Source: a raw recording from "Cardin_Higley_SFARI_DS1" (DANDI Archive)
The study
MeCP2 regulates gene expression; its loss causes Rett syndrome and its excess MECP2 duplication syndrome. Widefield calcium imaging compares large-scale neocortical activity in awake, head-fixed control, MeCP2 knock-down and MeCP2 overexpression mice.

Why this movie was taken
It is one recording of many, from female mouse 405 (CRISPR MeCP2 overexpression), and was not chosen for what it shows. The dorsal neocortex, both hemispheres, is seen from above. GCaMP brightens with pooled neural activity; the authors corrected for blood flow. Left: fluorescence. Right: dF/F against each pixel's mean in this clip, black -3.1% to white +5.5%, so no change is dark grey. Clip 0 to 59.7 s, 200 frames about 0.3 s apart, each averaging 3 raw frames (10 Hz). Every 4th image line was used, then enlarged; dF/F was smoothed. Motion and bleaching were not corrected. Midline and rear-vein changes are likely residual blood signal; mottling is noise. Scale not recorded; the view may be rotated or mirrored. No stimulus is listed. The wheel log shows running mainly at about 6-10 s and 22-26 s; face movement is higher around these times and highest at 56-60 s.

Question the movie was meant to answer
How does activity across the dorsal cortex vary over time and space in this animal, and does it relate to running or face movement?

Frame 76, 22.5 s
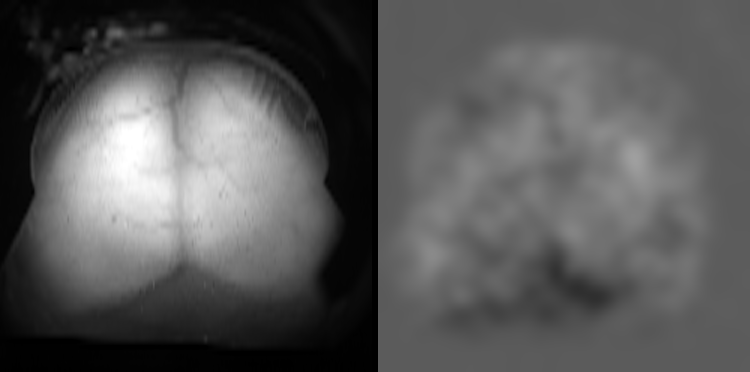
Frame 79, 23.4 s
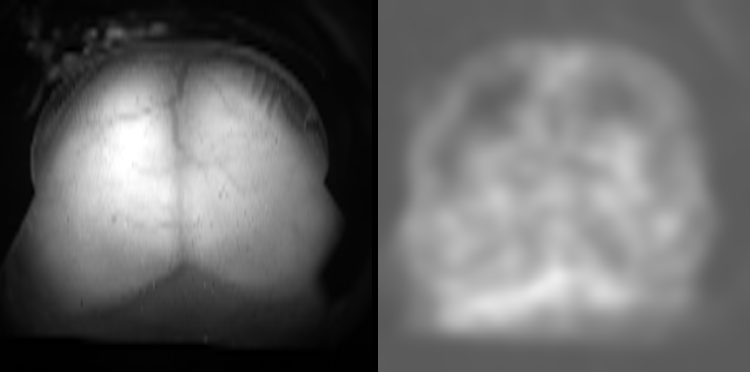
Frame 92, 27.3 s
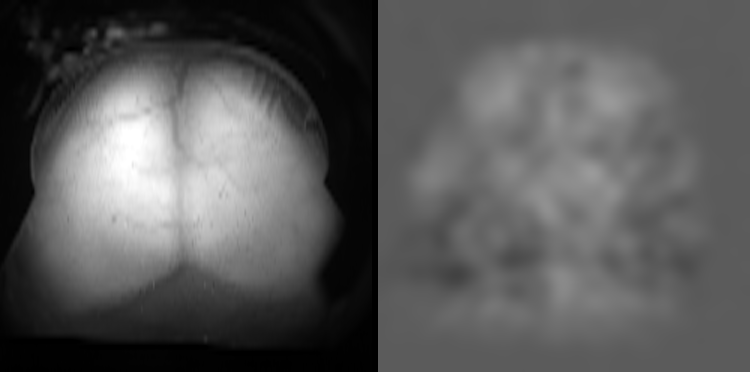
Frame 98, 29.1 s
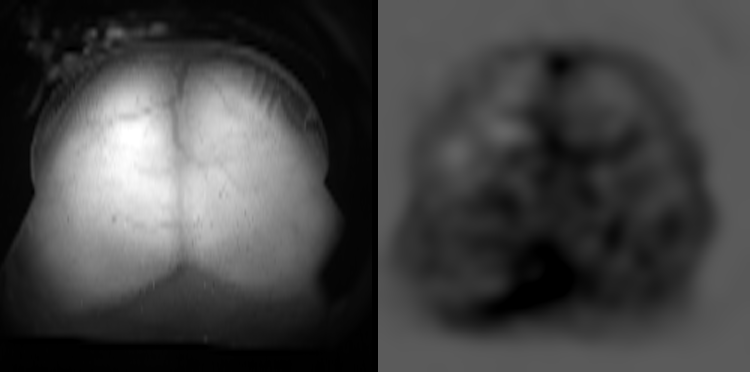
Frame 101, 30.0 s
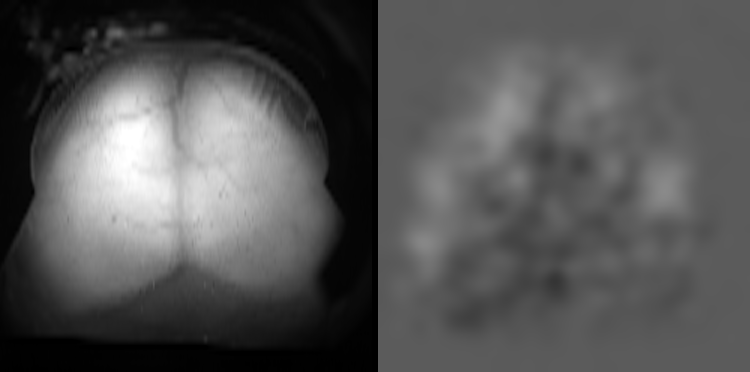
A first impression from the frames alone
Paired frontal islands sit out cortex-wide swings in both directions but can be active alone. Seen: at 23.7, 55.2 and 56.1 s these islands stay near average while central and posterior cortex reach their maximum. In the dark swings at 18.6 and 37.5-37.8 s they are also less depressed than their surroundings, and one of them is at 29.1 s. They can still change: they are among the brightest cortex at 26.4-27.0 and 50.4-51.0 s and fall below average at 57.0-57.3 s. The notes treat the weak recruitment during bursts and the sparing during dark swings as separate matters; being spared in both directions is a simpler shared description. Inference: this frontal module may receive little of the shared drive, or local inhibition may offset it, while it keeps its own motor or orofacial input. Rival explanation: the islands lie between large vessels and simply carry less residual blood signal, so they look spared whenever the vessels swing.

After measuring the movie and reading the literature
Front cortex patches follow cortex-wide swings only weakly
In this mouse, two matching patches at the front of the cortex brighten less than the tissue around them in 7 of 8 cortex-wide bursts and dim slightly less in 10 of 11 dark swings, but whether this is nerve-cell activity or blood signal from the vessels and rim around them is untested.

Three decisive tests could not be run: there is no calcium-independent channel, atlas registration or control mouse. One available test came out against a distinct island: after vein and rim signals are regressed out, island gain (0.00) equals anterior (-0.04) and lateral (0.03) neighbours, though not the posterior one (0.49).

What is seen is still real in the pixels. Two frontal patches, one per hemisphere, brighten less than the mean of their four neighbours in 7 of 8 bursts, and less than every neighbour in 6. At 56.1 s they measure 0.44 and 0.89% against 4.05% in posterior cortex. Located in one half of the clip and tested in the other, their gain is 0.32-0.44, against 0.59-0.68 for a ring. They also act alone, leading at 27.0 and 51.0 s and falling below average at 57.0-57.3 s, alike on both sides.

The sparing in dark swings is consistent in sign but small: less dark than the neighbours' mean in 10 of 11 troughs, less dark than all four in 6. Down-swing gain is 0.54-0.72 against 0.79-0.86, and without damping it nearly equals the posterior neighbour, 0.63 against 0.65. At 37.5-37.8 s the right patch is not spared. 'Sitting out both directions' therefore overstates it.

Processing could have made or hidden such patches. The panel damps dim edges, but dF/F rebuilt from the left panel keeps the islands lowest (0.32; neighbours 0.52-0.70), and they are neither dim nor clipped. The authors' blood correction and focus cannot be checked.

In five other movies frontal gain is below a ring in 5 for up-swings and 4 for down-swings. The distinct outline repeats poorly: beyond all four neighbours in 11 of 42 bursts and 11 of 42 troughs. A stronger deficit with face movement appears in this clip, but not in the same mouse's second clip.

My explanation, about 55%, is a frontolateral field weakly coupled to the shared swing, outlined partly by blood signal. Blood framing alone has about 30%. Reduced input, inhibition and orofacial drive are untested.

The nearest known result opened is PMC11209646: lateral motor cortex shows zero or slightly negative arousal coupling in voltage imaging, with orofacial movement lowering it. Movement-suppressed cells are enriched in anterior and lateral cortex (PMC11136495). GFP imaging warns of regional blood signals (PMC12119086). What is left as new is small: separate gains for up and down swings, strictly for this clip.

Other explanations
1. Residual blood signal frames vessel-poor tissue and explains the islands entirely: about 30%. FOR: regression equalises island, anterior and lateral gains near zero. Without damping, the anterior edge is brighter than the island in all 6 movies, as a blood-bearing rim would be. AGAINST: independent bilateral events at 51.0 and 57.0-57.3 s; posterior neighbour keeps 0.49. Vein and rim traces contain cortical light, so regression can also remove neural signal.
2. Movement-specific disengagement: about 12%. FOR: main-clip up gain 0.74 vs ring 0.78 with low face movement, 0.15 vs 0.46 with high; island-minus-ring interaction p 0.025 on overlapping shifts. AGAINST: the ring shows the interaction too; bursts are larger during movement; not repeated in 882 (still 0.53 vs 0.72, moving 0.47 vs 0.71).
3. Motion, focus, damping, clipping or averaging: about 3%. Damping and clipping tested and rejected for the main clip; focus untested.
4. MeCP2 overexpression as cause: untestable, no control. Island gain 0.36-0.56 in 4 overexpression movies (3 mice), 0.77-0.88 in 2 knock-down mice, with approximate placement and stronger vein signal in knock-downs. No probability is claimed.

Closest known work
NEAREST: PMC11209646 (opened by passages): widefield voltage and hemodynamics in awake mice. Same: sensory-motor and posterior cortex follow arousal, while lateral motor cortex averages zero or slightly negative correlation; orofacial movement lowers correlations in lateral motor areas; frontal hemodynamics correlate slightly negatively. Differs: voltage, pupil-based averages. Left as new: only the separate up and down gains and paired outline, in a MeCP2 mouse.
PMC11136495 (opened by passages): two-photon cells suppressed in high arousal/movement are more frequent in lateral and anterior regions including secondary motor cortex. Differs: cells, not paired islands.
PMC10120783 (opened by passages): anterior M2 connectivity rises at locomotion start and its fluorescence at stopping. Differs: connectivity and locomotion, not gain on bursts.
PMC12119086 (opened by passages): GFP shows regionally varied hemodynamic signals with locomotion; supports the blood rival.
PMC5883328 (opened by passages): arousal effects differ by area; its listed regions have no separate secondary motor area.
PMC8285666 (not opened; abstract): transient reduction in orofacial sensorimotor cortex in a licking task.

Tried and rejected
In-plane motion: none above 0.02 px; island correlation with motion 0.02 and -0.12. Choosing low spots by eye: rejected by split-half localisation. Damping and clipping: island stays lowest without damping. Rebound after bursts: island minus ring is most negative at lag 0 and only decays, so none seen. Face movement as an additive driver: p 0.235. Movement-specific gain: main clip only, not 882. Genotype effect: not testable. My earlier finding that no other movie had a lowest island was partly due to rim damping; undamped it is 3 of 5, with tiny margins.

